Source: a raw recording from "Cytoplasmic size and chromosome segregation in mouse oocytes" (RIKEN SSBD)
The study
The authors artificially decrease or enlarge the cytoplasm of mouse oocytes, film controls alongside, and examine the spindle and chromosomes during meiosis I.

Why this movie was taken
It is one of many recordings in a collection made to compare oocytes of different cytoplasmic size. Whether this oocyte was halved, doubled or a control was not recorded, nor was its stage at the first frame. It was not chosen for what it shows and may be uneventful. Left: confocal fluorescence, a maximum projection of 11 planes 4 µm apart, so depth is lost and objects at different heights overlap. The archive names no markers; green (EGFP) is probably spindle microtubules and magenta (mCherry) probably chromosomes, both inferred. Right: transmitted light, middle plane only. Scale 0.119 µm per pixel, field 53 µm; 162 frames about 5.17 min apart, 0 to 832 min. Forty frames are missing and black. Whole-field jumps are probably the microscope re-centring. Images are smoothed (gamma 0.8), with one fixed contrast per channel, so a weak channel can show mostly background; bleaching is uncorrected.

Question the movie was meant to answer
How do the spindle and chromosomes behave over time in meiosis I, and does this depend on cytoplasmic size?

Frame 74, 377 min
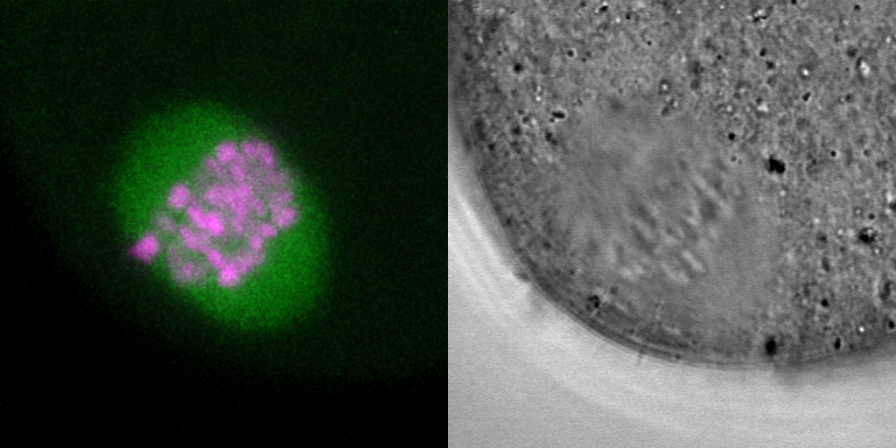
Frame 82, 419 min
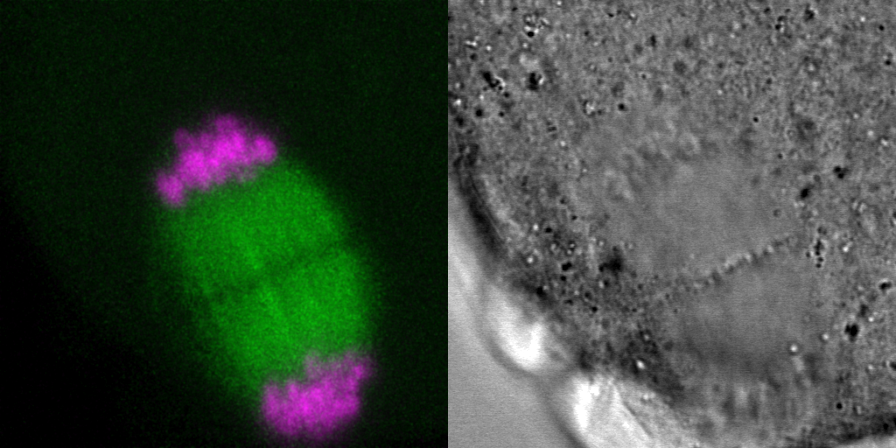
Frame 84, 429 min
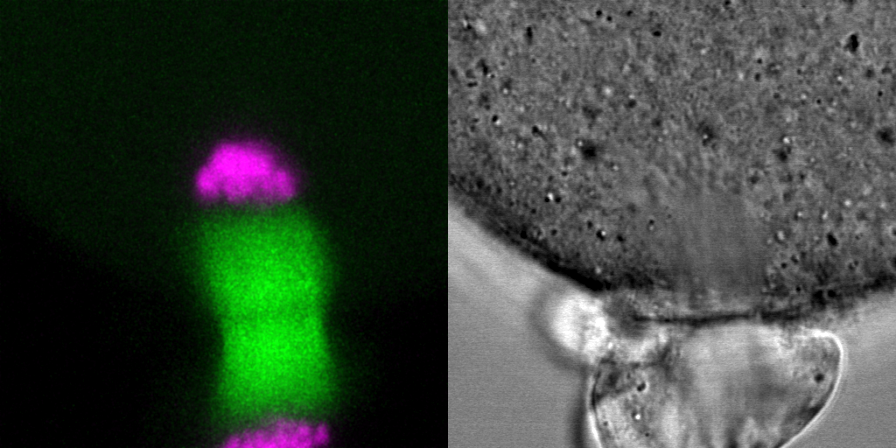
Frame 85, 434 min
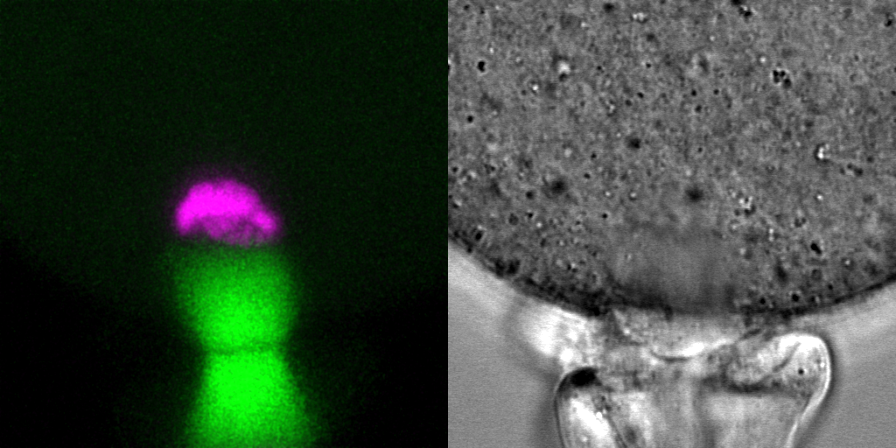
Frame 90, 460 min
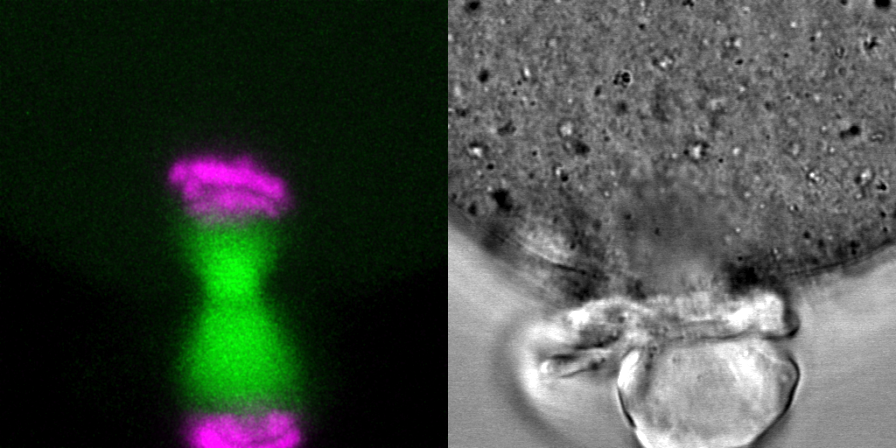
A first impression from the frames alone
Anaphase starts side-on to the cortex; the furrow begins on one side and the spindle then turns end-on. Seen: the spindle lies along the cortex when homologues part. By 413 to 419 min two blebs flank a cleft on the near cortex, in line with the midzone, and by 429 min half the spindle projects through the cell edge. The protrusion is about 30 µm wide. Known: spindle rotation with one-sided ingression is described for meiosis II, whereas meiosis I spindles usually arrive pole-first. Inference: a spindle too wide or too close to the side cortex may fall back on a meiosis II-like route and give a large polar body.

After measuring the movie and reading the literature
Side-on egg spindle swings end-on during division
In one mouse egg cell that began with two nuclei, the chromosomes started to separate while the spindle lay along the cell edge, and within about 26 minutes the spindle stood end-on and half outside the cell; one of two smaller cells did much the same, and published work already describes it in ordinary eggs.

Three tests come first because they are missing. Rolling of the cell could not be tested directly: granule tracking matched only 4 to 7 patches per frame pair. Depth is lost in the projection. There is no known control and no actin or RhoA label. So the turn is seen; its cause is not tested.

What is seen is clear. At the last metaphase frame (403 min) the spindle axis is 86 degrees from the local cortex normal, that is, along the cell edge. Homologues have parted by 408 min (81 degrees). The angle is 77 at 413 min, 49 at 419 min, 11 at 429 min and 1 at 465 min. At 413 min two blebs flank a cleft on the near cortex beside the midzone, and one bleb then takes in a spindle end. The spindle midpoint moves from about 20 µm inside to the cell edge. Rolling in the image plane would leave the angle to the local cortex unchanged, so it is an unlikely explanation (inference). A tilt in depth could have altered the onset angle, though both chromosome rows are sharp in one transmitted plane at 408 min. The far cortex is out of view.

The first reader did not note that this cell starts with two nuclei. It shows 29 to 34 resolved chromosome bodies, against 15 to 16 in two one-nucleus cells. Its wide spindle, about 21 µm, probably reflects doubled chromosomes as well as extra cytoplasm (inference).

Side-on onset with a later turn occurred in 2 of 3 anaphases. The second, L45, has one nucleus, a small body and a 13 µm spindle; it goes from 69-84 degrees to about 19 and stays at 19-30, never fully end-on. The third, 2014 L30, goes pole-first. The other cell that looks fused, L32, shows no anaphase in the frames viewed. Width is therefore not required, but three cells cannot say whether it raises the frequency. Relative to a local cell diameter of about 80 µm the polar body is not large (0.3 to 0.37, against published controls of 0.41 to 0.43), though the full diameter is out of view and the absolute width matches or exceeds the small cells.

The nearest paper, PMC6168559, already describes meiosis I spindles that are not perpendicular, furrow only on the near side, and can still divide asymmetrically. Two measurements fit it less well: the midzone was 15 µm deep, not 7, and the cleft came early. What is left as new is one two-nucleus oocyte doing this. Of the source paper only the abstract was readable.

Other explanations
1. Rigid rolling of the whole cell explains it: about 5%. For: the decisive test failed. Patch tracking between successive frames 76-84 gave only 4-7 consistent patches of 34-90, although it recovered synthetic 5, 10 and 20 degree turns. Against: in-plane rolling leaves the angle to the local cortex unchanged, and half the spindle leaves the cell.
2. Projection: the spindle was tilted or the nearest cortex lay above or below, so the onset angle is wrong: about 15%. For: 4 µm planes are collapsed, and blebs go out of focus at frame 82, so depth changed. Separation growing to 31.7 µm could include un-tilting as well as elongation. Against: both chromosome rows are sharp in the single transmitted plane at frame 80 and the blebs are sharp there at 81.
3. Spindle width or double chromosome content causes the side-on start: about 15%. Against: L45 (13 µm wide) does it too. For: only one wide spindle was seen in anaphase, so an effect on frequency cannot be excluded.
4. Abnormally large polar body: about 10%. Width 23-30 µm over a local fitted diameter of about 80 µm gives about 0.3-0.37; L45 about 0.45, 2014 L30 about 0.36; published controls 0.41-0.43, 'large' over 0.50 (PMC7341875). The main cell's full diameter is not in view and widths are by eye; absolutely, 23-30 µm is equal to or wider than L45 (25) and 2014 L30 (20).
5. Blebs are an artefact of manipulation or light: about 15%. Blebs appear at anaphase in L45 too, but both cells may be manipulated; no untouched control was available.

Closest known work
PMC6168559 (opened), nearest. Mouse meiosis I, untreated oocytes, Fig. 8 as described in text and caption. Same: non-perpendicular spindles at anaphase onset, furrowing only at the near cortex (n = 11), and asymmetric division when one pole anchors and the spindle migrates (n = 13). It also cites earlier claims of a parallel meiosis I spindle rotating 90 degrees. Different: untreated oocytes rather than one with two nuclei; the anchored class delays furrowing. Left as new: one two-nucleus oocyte with a 21 µm wide spindle doing it, with an early cleft.
PMC8448345 (opened): meiosis II, furrow ingression and chromosome attraction turn the spindle. Other division; has labels and a model.
PMC3179692 (opened): meiosis II, one-sided midzone furrow, rotation, then two-sided furrow. Same sequence, other division.
PMC7341875 (opened): polar-body and spindle size norms in meiosis I.
PMC8254173 (not opened, search): human giant diploid oocytes; chromosome numbers.

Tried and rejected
Granule tracking as a test of rolling: failed on the real frames, worked on synthetic rotations; no conclusion. Nearest-point tangents and a soft circle fit were unreliable because polar body, field edge or neighbouring cells entered the contour; they gave 50-51 degrees at main frames 83-84 where RANSAC gives 10-25, and are superseded by a check. Discarded in a check: main frames 85-86 (one set in field), L45 frame 87 (9, 67, 66) and 2014 L30 frames 117-118 where thresholds disagree. Not done: full-cell diameter and polar-body volume (partial field, one transmitted plane), and a comparison across size classes (labels not recorded, three anaphases).

